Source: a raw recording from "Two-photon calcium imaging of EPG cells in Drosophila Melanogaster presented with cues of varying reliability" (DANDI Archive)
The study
The authors image EPG neurons, the head-direction (compass) cells of the Drosophila central complex, in head-fixed flies walking on an air-supported ball with a visual stripe and/or wind as direction cues. They ask how cue reliability shapes the head-direction signal and how cues are combined and learned.

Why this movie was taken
It is one of many recordings across flies and cue conditions. Adult female fly 32 (60D05/GCaMP7f) has wind as its only direction cue, in closed loop (it moves with the fly's own turns), in a final block after stripe and wind were paired. The protocerebral bridge runs across the frame; each half maps the full circle of directions. GCaMP7f brightens with calcium. Top: fluorescence, mean of 12 planes, so depth is lost. Bottom: rise above each pixel's 20th percentile in this clip, more smoothed; leftover brain movement also shows. 183 frames, about 0.33 s apart (3 volumes averaged), 0 to 59.5 s, motion-corrected in plane, contrast fixed; possibly rotated or mirrored. Scale not recorded. Ball heading stayed within about 115° of its start until about 39 s, then turned mostly one way, to about -600° by 51 s, changing little after. The clip was picked as the most turning of three random stretches.

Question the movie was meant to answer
How does EPG activity across the bridge relate to the fly's turning when wind is the only direction cue?

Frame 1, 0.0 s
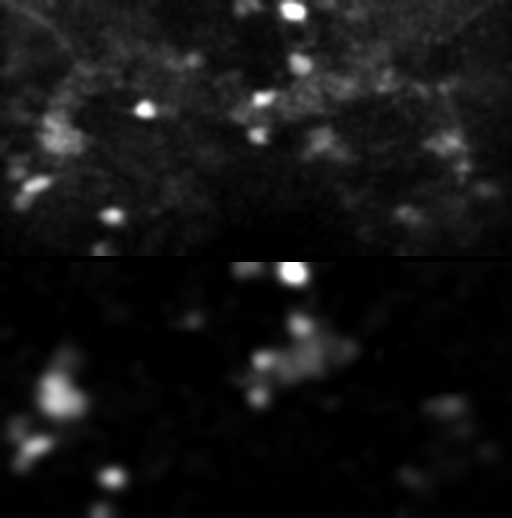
EPG neurons, the fly's compass cells, collect direction signals in the ellipsoid body and send axons to the protocerebral bridge, the arched neuropil crossing this field. In other work, neighbouring EPGs excite the network locally while broad inhibition suppresses the rest, leaving one bump of activity. Because each half of the bridge carries the full circle, that bump appears twice, and both copies shift in the same direction along the bridge as the fly turns. Turning signals push the bump, while sensory inputs, here probably wind signals reaching EPGs through ring neurons, anchor it. The experiment asks how well wind alone keeps the bump tied to heading after wind was paired with a stripe.

At the start the compass holds a paired bump: GCaMP7f calcium is raised strongly at the outer end of one half and more weakly in the inner part of the other, with most of the bridge between them quiet. That spacing fits two copies of one heading. A faint rise at the opposite outer end may be the bump's wrapped flank. The compact bright spots are probably EPG cell bodies. Several are elevated along with the bump, but one beside the bridge is bright without rising above its own baseline. One frame cannot say which heading this represents.

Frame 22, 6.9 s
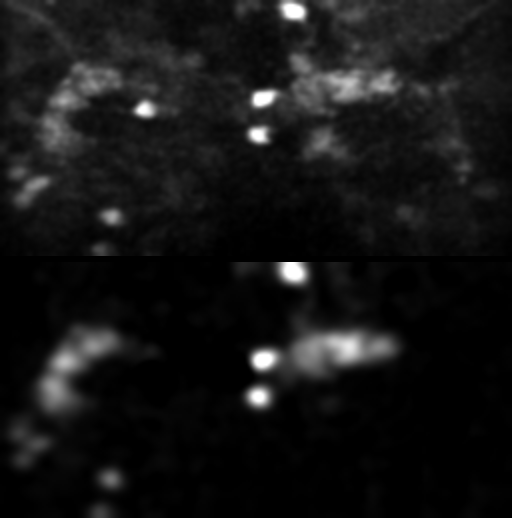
The compass bump rocked one way, then moved further back the other way. Up to about 2.3 s, calcium rose at the second half's outer end and faintly at the first half's inner end, while the original patches weakened. This supports the wrapped-flank reading: a bump leaving one edge of a half re-enters at its other edge. It had partly returned by 2.9 s, held until about 4 s, and then between 4.6 and 6.9 s EPG activity spread inward from the first half's outer end and outward along the second half, while the second half's outer end fell quiet. Both copies thus shifted the same way along the bridge, as expected for one heading estimate.

Two midline cell bodies brightened with this shift as others dimmed, suggesting that different EPGs now carry the bump. The second half's copy also strengthened, perhaps because turning inputs added drive. The fly itself turned this way: heading was 18° to one side of its start at 1.5 s, had crossed to the other side by 3.0 s and reached about -46° at 6.0 s. Modest turns therefore probably pushed the bump in both directions, though wind moved with those turns and may have helped. Undirected drift is less likely.

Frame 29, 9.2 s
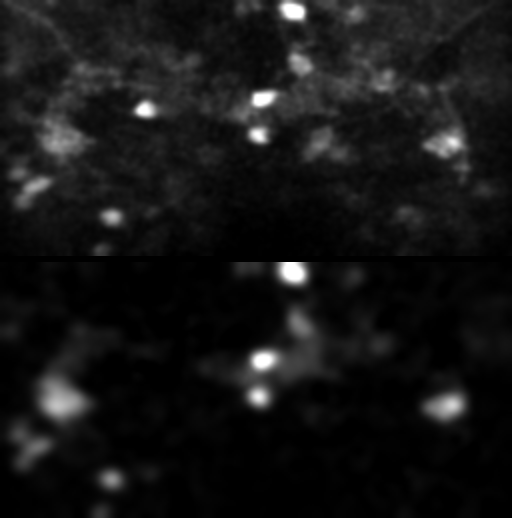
The compass bump advanced by most of another patch, then reversed and swung back. Until about 7.5 s, EPG calcium spread inward along the first half and outward along the second. Between 7.8 and 8.5 s both copies jumped the other way: the first half's copy gathered at its outer end, while the second half's weakened and retreated toward the midline. Calcium then rose at the second half's outer end, with only a faint rise at the first half's inner end, again fitting one bump wrapping around each half.

The dim trail in the second half is probably the last of the decaying calcium, since GCaMP7f lags firing. A fast counter-turn accompanied this reversal: heading went from -68° at 7.5 s to 41° at 9.0 s, about 110°, and the bump moved by about as much. Turning signals, wind moving with the turn, or both could have pushed it, but drift without a turn is unlikely.

The two midline cell bodies stayed bright as the bump moved back, weakening my earlier suggestion that they track its position; somatic calcium may be slower.

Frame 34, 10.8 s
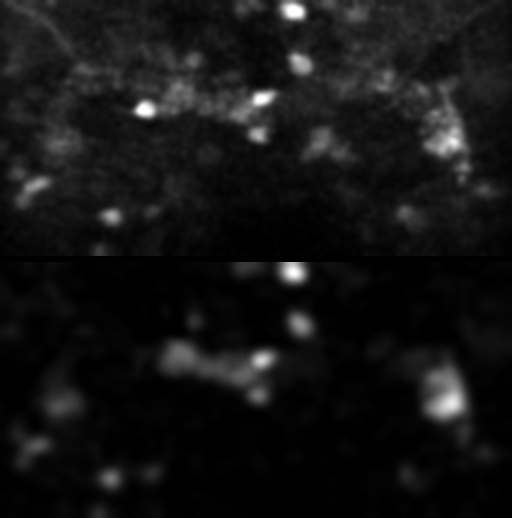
The compass bump completed its swing back across the wrap point, then settled. The main step came between 9.2 and 9.5 s: EPG calcium appeared along the inner part of the first half, and the second half's outer copy strengthened and extended inward, while the last midline trail in that half disappeared. Both copies therefore kept moving in the same direction. From 9.8 s the new positions barely moved and only filled in slightly, while the first half's outer end faded gradually. That fading patch is probably decaying calcium plus a residual flank, while inhibition from the new bump suppresses the EPGs that held the old one.

The fly finished a quick turn and then nearly stopped turning: most of its swing was over by 9.0 s, and heading gained only about 25° more by 10.5 s. The bump's last step therefore came slightly late, as turning drive passed through the network and calcium caught up; wind shifting with the fly may also have helped place it.

The two midline cell bodies now dim over about a second, and a neighbour above them brightens. This partly restores the idea that somata follow the bump, with a delay.

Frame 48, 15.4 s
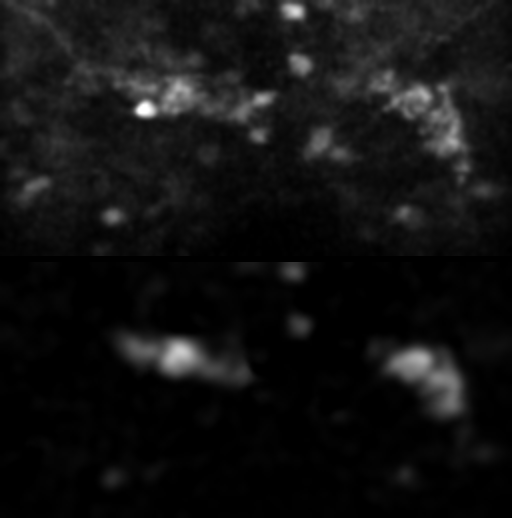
The compass bump crept further in the direction of its last swing, away from the wrap point, at a fraction of that swing's speed. EPG calcium in the second half spread inward from the outer end, and the first half's copy spread outward from the midline. Both copies thus shifted together along the bridge. The advance wavered before 13.1 s, then built from 13.7 to 15.4 s, when the second half's strongest activity passed to the neighbouring, more inward patch, perhaps one glomerulus along.

The patch at the first half's outer end was still visible at 11.4 s and nearly gone by 13.1 s. That is rather long for leftover calcium alone, which favours a real wrapped flank, lost as the bump moved on and inhibition took over.

A small turn and return fits the early wavering, since heading rose from 67° to 89° by 12.0 s and fell to 72° by 13.5 s. The later creep has no such match: heading was still 73° at 15.0 s. Drift, a gradual correction by wind, or a brief turn between the 1.5 s heading readings remains possible. Several cell bodies, including the midline pair and the neighbour above, dimmed over seconds, consistent with somata following the bump slowly.

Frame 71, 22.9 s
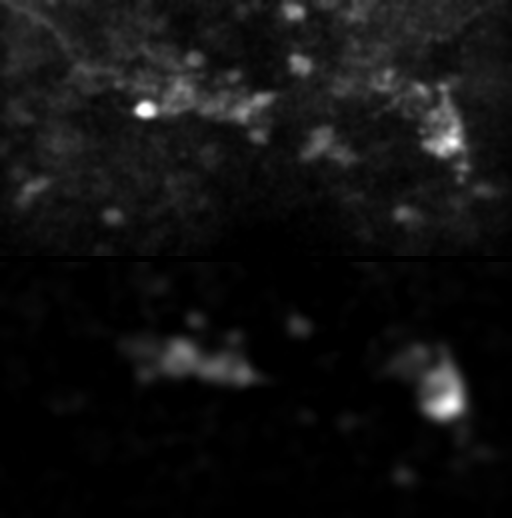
The compass now rocks around one heading instead of moving steadily. By 16.7 s the EPG bump had slipped back: calcium in the second half concentrated at its outer end, and the first half's copy shifted toward the midline. It returned by 19.0 s, reversed at 20.3 s, returned at 21.6 s and swung back again by 22.9 s. The creep I described up to 15.4 s therefore now looks like one leg of this rocking.

Both copies moved together each time, by some 30 to 55°, about one glomerulus. The larger legs follow the fly's own left-right turning: heading fell to 49° at 16.5 s, rose to 114° at 19.5 s and was back to 77° at 22.5 s. The short return at 21.6 s has no matching turn in the heading, which is read only every 1.5 s, so there a brief turn or network jitter is possible. Recurrent excitation, and perhaps wind, keeps the bump near one place.

At 22.9 s the second half's copy is about twice as strong as the first's. The imbalance was the same at 10.8 s, when the bump stood here after turning the other way, so it more likely reflects uneven reporter signal along the bridge than turning drive. One soma above the midline faded by 19.0 s, stayed dim at 20.3 s and recovered by 22.9 s, following the rocking only loosely.

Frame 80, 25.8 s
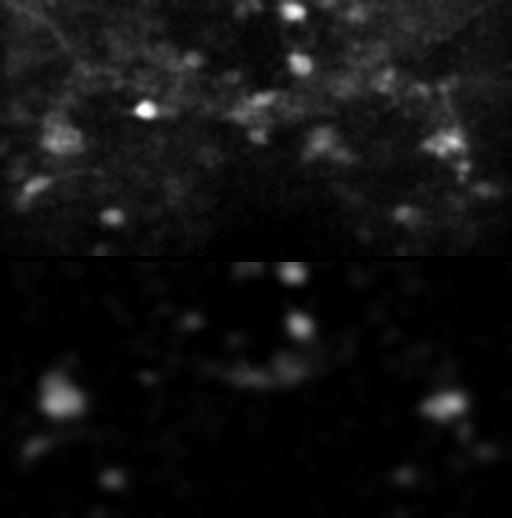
The compass bump broke out of its rocking and moved back to the wrap point, retracing in reverse its swing of 9 to 10.8 s. A last small rock away from the wrap point strengthened the more inward patch of the second half by 24.2 s. It then reversed: the first half's copy retreated toward the midline, while the second half's narrowed to its outer end. By 24.8 s EPG calcium was rising at the first half's outer end; it was strong by 25.5 s, as a weak signal reached the inner second half. Each copy now straddles its half's two edges, as one bump at the wrap point should.

The fly's turning probably drove this shift, since heading fell by about 50° between 24.0 and 25.5 s, with inhibition silencing the EPGs left behind; wind moving with that turn may have contributed.

Cell bodies above the midline and beside the first half's outer end brightened within about a second, so some somata follow the bump faster than I suggested.

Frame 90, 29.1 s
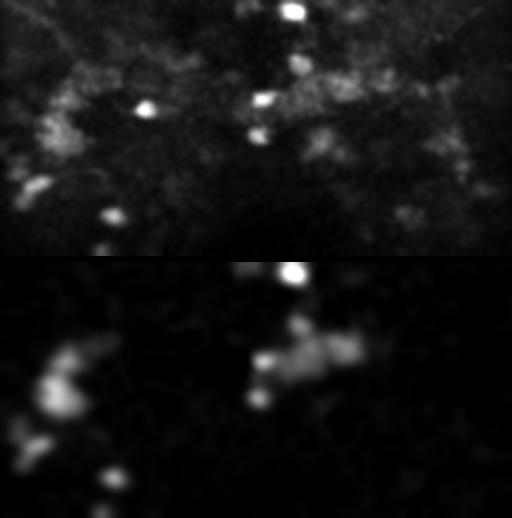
The compass bump kept moving past the wrap point, with one step back on the way. From 25.8 to 27.5 s, EPG calcium faded at the second half's outer end, spread outward from the midline along that half, and began spreading inward from the first half's outer end. By 28.1 s it had slipped back: the second half's outer end was active again and both advancing fronts had shrunk. Between 28.4 and 29.1 s it swung forward further than before, silencing that outer end within about 0.7 s, so calcium decay need not hide fast moves.

The advance and the step back follow the fly's turning: heading went from 19° at 25.5 s to -36° at 27.0 s and was back at -5° by 28.5 s. The last forward swing is too brief for heading read every 1.5 s, so a quick turn is likely but unconfirmed, and network jitter remains possible there.

The midline soma pair brightened, as it did when the bump was here at 6.9 s, and stayed bright through the slip. The soma above them dimmed, recovered and dimmed again with the rocking. Somata thus seem to prefer particular bump positions but respond at different speeds, perhaps because their directional tuning differs.

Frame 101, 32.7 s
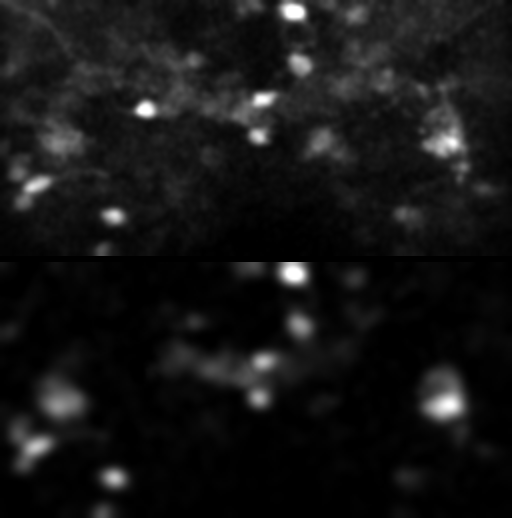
The EPG bump hovered around the wrap point, then swung quickly back across it, undoing the forward move that ended at 29.1 s. By 29.8 s it had slipped back: calcium returned at the second half's outer end, while that half's inner copy and the first half's inward extension both shrank. The bump edged forward again by 31.4 s, nearly silencing that outer end, and began to return at 32.0 s. By 32.7 s the second half's outer copy was strong and reached inward, the first half's inner part lit up, and the former copies faded, so both shifted together.

Each of these moves follows a turn: heading was 20° at 30.0 s, -21° at 31.5 s and 51° at 33.0 s. The counter-turn of about 70° in 1.5 s therefore probably drove the last step, and the compass clearly responds to turns smaller than 45°. Self-motion signals and the wind, which swings round with the fly, could each supply the push.

The midline soma pair stayed bright through 32.0 s and dimmed only slightly at the swing, again suggesting that somata can lag the bump.

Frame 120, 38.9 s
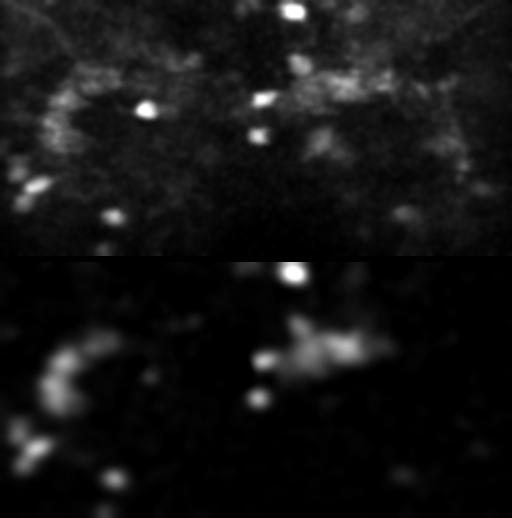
The compass bump gave up its last swing within about two seconds, hovered at the wrap point, then jumped forward. By 34.7 s EPG calcium had faded at the second half's outer end and along the first half's inner part, while the second half's inner part filled in faintly, as heading fell from 51° at 33.0 s to 8° at 34.5 s. Small shifts back at 36.0 and 37.9 s, with an advance between them, kept each copy split across its half's two edges. Between 37.9 and 38.9 s the second half's outer end fell silent, and both copies moved on together by about 65°: inward over several patches of the first half and outward along the second.

The jump looks late. The fly had already turned from 7° to -38° between 36.0 and 37.5 s, yet the bump did not leave the wrap point until after 38.2 s. Turning drive may have needed to overcome recurrent excitation holding the bump, or a brief counter-turn went unrecorded.

The second half's inner copy is much stronger after the jump. Recruited turning inputs could strengthen it, but it was nearly as strong here at 6.9 s, so uneven signal along the bridge may also contribute. The midline soma pair dimmed by 33.7 s, about a second after the earlier swing, and brightened with this jump, supporting a position preference with a short delay.

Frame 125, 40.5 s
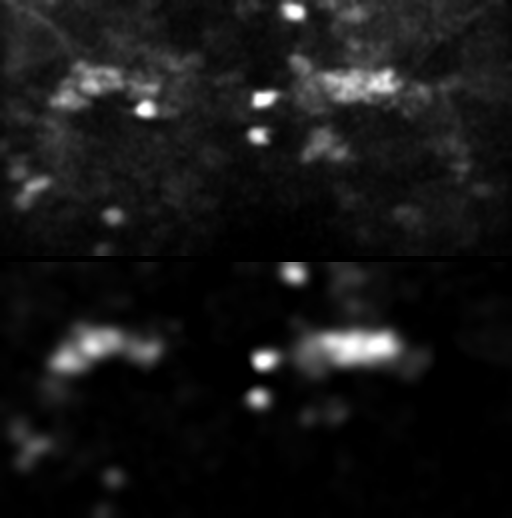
The compass bump keeps advancing in the direction of its last jump, now without slipping back. EPG calcium drains from the first half's outer end by about 39.9 s while it builds further inward. In the second half, the strongest activity moves outward by about a patch. Progress slows around 39.6 to 40.2 s, then both leading edges reach a fresh patch at 40.5 s. Each half now holds one continuous copy clear of the wrap point.

The fly is now turning steadily, by about 70° between 39.0 and 40.5 s, so the sustained turn is driving this advance, although wind moving with the fly could contribute. In other work, PEN neurons recruited by turning excite EPGs beside the bump and pull it along (PMC5440168). Both copies also brighten, which turning drive could explain, but they were at least as bright when the bump stood here at 7.5 s, so uneven signal along the bridge is an alternative.

Somata beside the first half's outer end dim as the bump leaves, and two faint ones below the second half brighten. The midline pair stays bright, suggesting broad tuning or slow decay.

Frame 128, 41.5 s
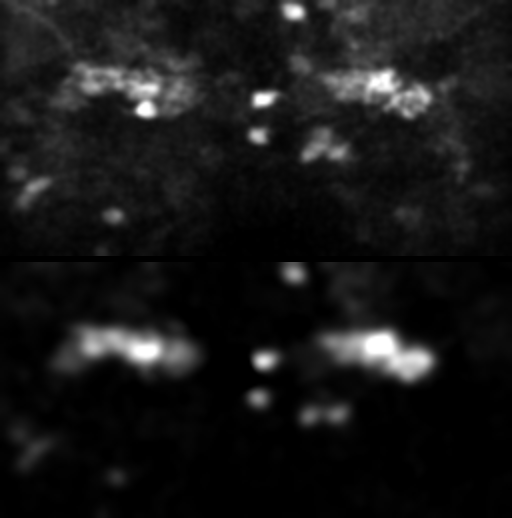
The EPG bump keeps advancing without slipping back, by roughly one patch in a second, as new compass cells are recruited ahead of it and those behind fall silent. In the first half, the strongest calcium passes inward to the neighbouring patch, and a further patch lights up beyond it by 41.5 s. In the second half, the outer patch that was only faint at 40.5 s rises in every frame, while the part nearest the midline fades.

If each patch is a glomerulus, about 45° of heading, this speed is close to the ball's average of some 40 to 60° per second between 39 and 51 s. That supports the sustained turn driving the bump, probably through PEN excitation at the leading edge and inhibition behind, though wind cannot be separated from turning here.

The two somata below the second half brighten, while the soma above the midline and the lower of the midline pair dim. The upper one dims only slightly, so that pair is not a single unit and may differ in tuning.

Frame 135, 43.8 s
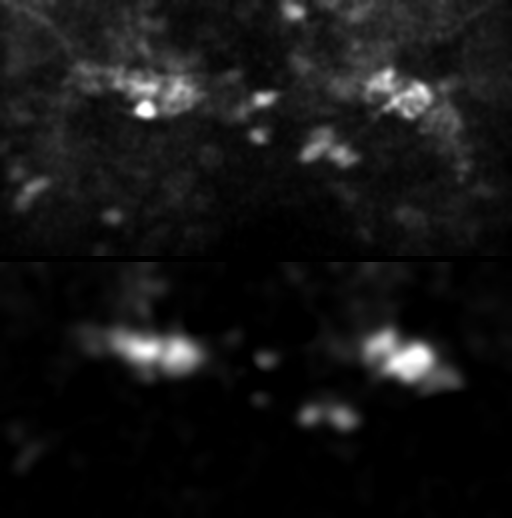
The EPG bump finishes one more step and then nearly stops, because the fly has stopped turning. By 42.2 s calcium peaks in the second half's next outer patch, while the tail nearest the midline disappears; the first half's copy also shifts inward and loses its outer tail. From 42.5 s both copies hold almost still, apart from a faint new patch at the second half's leading edge. Each copy is now narrower, as expected once calcium left behind by movement decays and inhibition silences the trailing EPGs.

Heading barely changes in this pause, from -235° at 42.0 s to -226° at 43.5 s, so the compass halts with the fly rather than under-rotating. The second half's copy is nevertheless at its brightest so far, which turning drive alone cannot explain; its position along the bridge or the fly's walking state may matter more.

The soma above the midline and the midline pair keep fading, while the two below the second half stay active. A thin process emerging from the active patch toward those two is probably an EPG neurite, which would explain why they follow this bump position.

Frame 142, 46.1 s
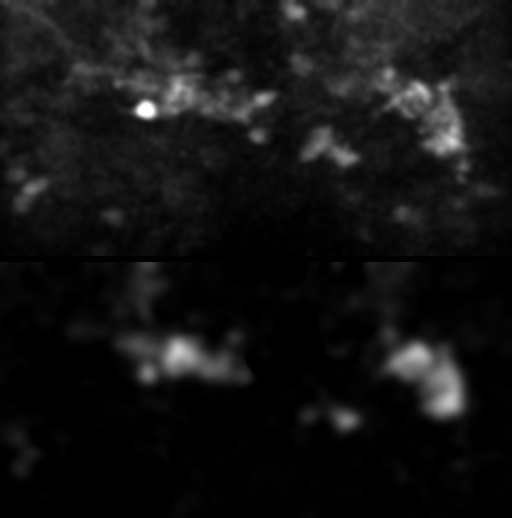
The EPG bump leaves its hold and moves on in the same direction, as the next compass cells are recruited and those behind fall silent. It barely moves until 44.1 s. By 45.1 s calcium has risen at the second half's outer end and fallen in its trailing inner patch, while the first half's copy fades outwardly and extends toward the midline. After a slight slip at 45.4 s, the second half's outer end nearly matches the former peak by 46.1 s.

Both copies are dimmer than at 43.8 s, so movement does not always strengthen the bump as it did near 40 s. Drive may be weaker, or activity may be shared between neighbouring EPG groups in mid-step. The bump moves about 55° in 2.3 s, roughly 25° per second, and the fly turns at about the same rate, from -226° at 43.5 s to -306° at 46.5 s. The slow advance therefore reflects slow turning, not a compass falling behind.

The midline somata fall to baseline. Of the two below the second half, one fades while the other stays active, so they too differ in tuning. The bright soma beside the first half rises above baseline, as it did briefly near 1.6 and 4.2 s with the bump elsewhere, so it does not follow one bump position.

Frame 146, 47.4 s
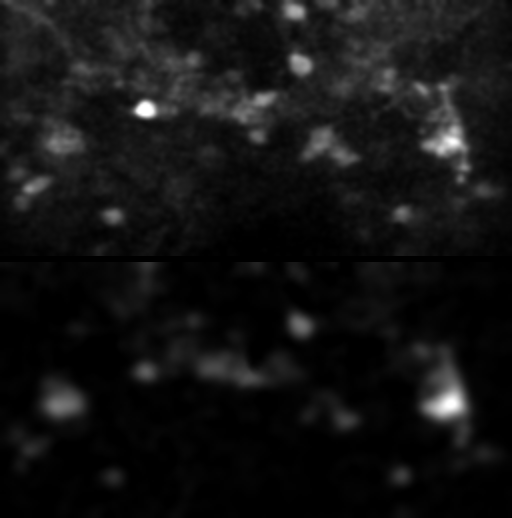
The EPG bump finishes crossing each bridge half and begins to re-enter at the opposite edge, so it is back at the wrap point after most of a circle. Until 46.8 s the copies only lean forward. Then the first half's trailing patch collapses and its remaining calcium sits toward the midline, while that half's silent outer end switches on by 47.1 s and strengthens by 47.4 s. The second half's copy condenses brightly at its outer end.

The bump now looks as it did around 25 s, not yet as it did before the jump at 37.9 s. It has travelled some 300 to 315° in 9.5 s, about 33° per second, and the ball turned by about 300° in that time. Despite the pauses, the compass has therefore kept up with the sustained turn so far, though turning and wind remain inseparable.

The soma above the midline brightens, as it did when the bump returned to the wrap point near 25 s, while the two below the second half dim. The bright soma beside the first half stays raised after the neighbouring bridge falls silent, so its rise is its own.

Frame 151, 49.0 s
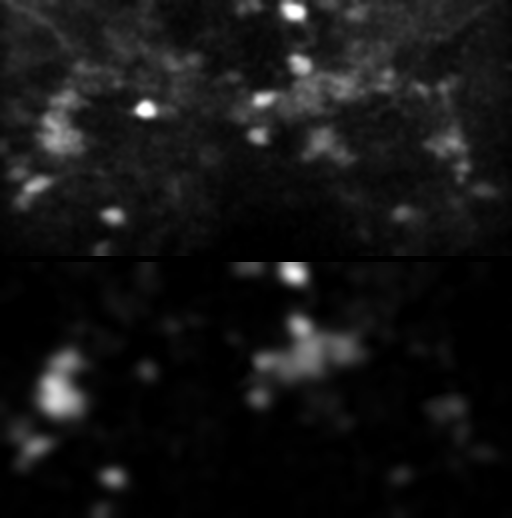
The EPG bump completes its re-entry at the opposite edge of each bridge half, slowly at first and then in one quick step. Until 48.7 s, calcium builds at the first half's outer end while the second half's outer copy fades and activity at the midline passes from the first half into the second. By 49.0 s that outer copy has nearly gone, the second half's inner copy has spread outward, and the first half's has extended inward. The fly is turning faster here, at about 60° per second from 48.0 to 49.5 s, with inhibition silencing the old copies, though wind could also have shifted the bump.

The bump still falls a little short of its 38.9 s position, having moved about 330° in 10 s, while the ball turned about 370°. It therefore trails the fly by roughly 40°. Network and calcium delay during a fast turn would produce this, but so would mild under-rotation.

The midline soma pair brightens with the step, supporting its position preference. A soma farther above the midline rises earlier and gradually, while the bright one beside the first half dims.

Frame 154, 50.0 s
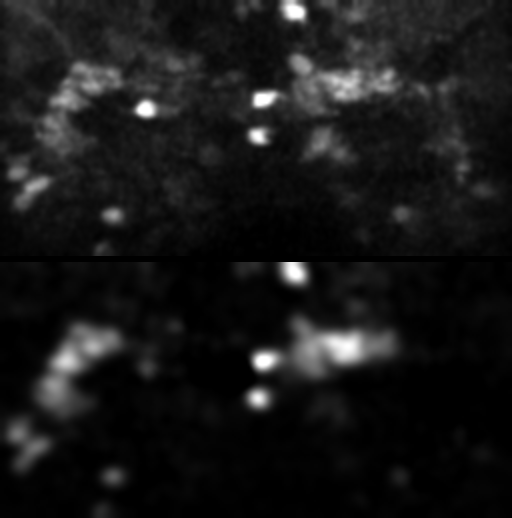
The EPG bump keeps advancing in the same direction, as compass cells ahead of it are recruited and those behind are silenced. By 49.4 s the remnant at the second half's outer end is gone. Calcium then shifts outward along that half, reaching a fresh patch by 50.0 s while the part nearest the midline fades. In the first half, activity drains from the outer end and builds further inward. Both copies move about one patch in a second and now sit near their 39.4 s positions, one full lap in 10.6 s.

The fly turns faster than that, at 60° per second or more, and has covered roughly 60° more than the bump over the same lap. The compass is therefore trailing most clearly here, through delay, under-rotation or both.

The second half's copy brightens strongly, but the first half's mainly redistributes. Both reach almost the same strengths as on the last pass through here, so the brightening probably reflects uneven reporter signal along the bridge more than the turning drive I proposed at 40.5 s.

The midline soma pair brightens in every frame and the soma just above it dims, repeating their position preferences from the first lap.

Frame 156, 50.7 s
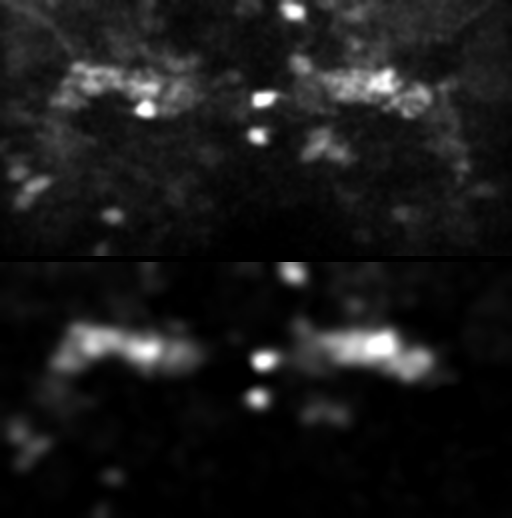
The EPG bump speeds up near the end of the sustained turn, advancing one to two patches in 0.7 s as new compass cells are recruited ahead of it. Most of the step falls after 50.3 s. In the second half, peak calcium passes outward to the next patch and another lights up beyond it; in the first half, two patches toward the midline switch on while the outer end falls nearly silent. The bump moves at about 95° per second, and the fly is in its fastest turn, averaging about 85° per second since 49.5 s, so a fast burst of turning probably drives it.

Each copy is stretched, with a bright front and fading rear, probably because trailing calcium decays more slowly than the bump moves. The bump now sits near its 41.2 s position one lap later, about 440° on from 38.9 s, against roughly 500° for the ball. It still trails by about 60°, as slow calcium and network delay would give at this speed, though mild under-rotation remains possible.

The two somata below the second half brighten again, as on the first lap, while the midline pair stays bright.

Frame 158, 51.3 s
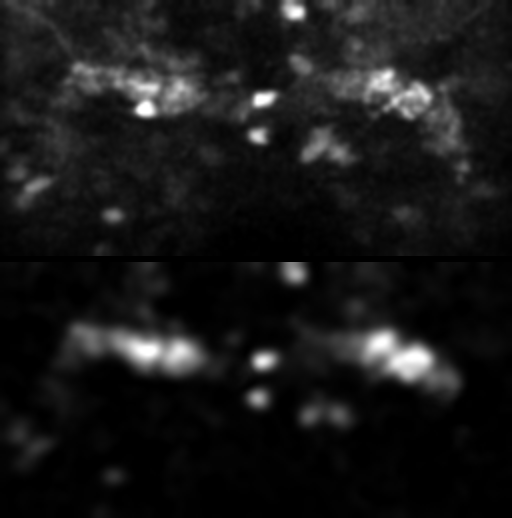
The EPG bump advances by up to one more patch as the sustained turn ends, and its front then slows. Most of the step comes by 51.0 s: in the second half, peak calcium passes to the next outer patch and a faint one appears beyond it, while the first half's patch nearest the midline strengthens. By 51.3 s the fronts gain only a little, but the trailing EPGs keep dimming at the first half's outer end and the second half's inner part.

The fly stops its fast turn at about 51 s, near -600°, so turning drive recruits fewer EPGs ahead while decaying calcium and inhibition clear those behind; wind may also begin to hold the bump. The compass is back at the position it held from 42.2 to 43.5 s, one lap later. Its travel since 38.9 s is about 490°, against roughly 525° for the ball, so it trails by only about 35°. The gap is closing as the turn ends, which favours delay over lasting under-rotation.

The two somata below the second half brighten further as the midline pair begins to dim, repeating their first-lap order.

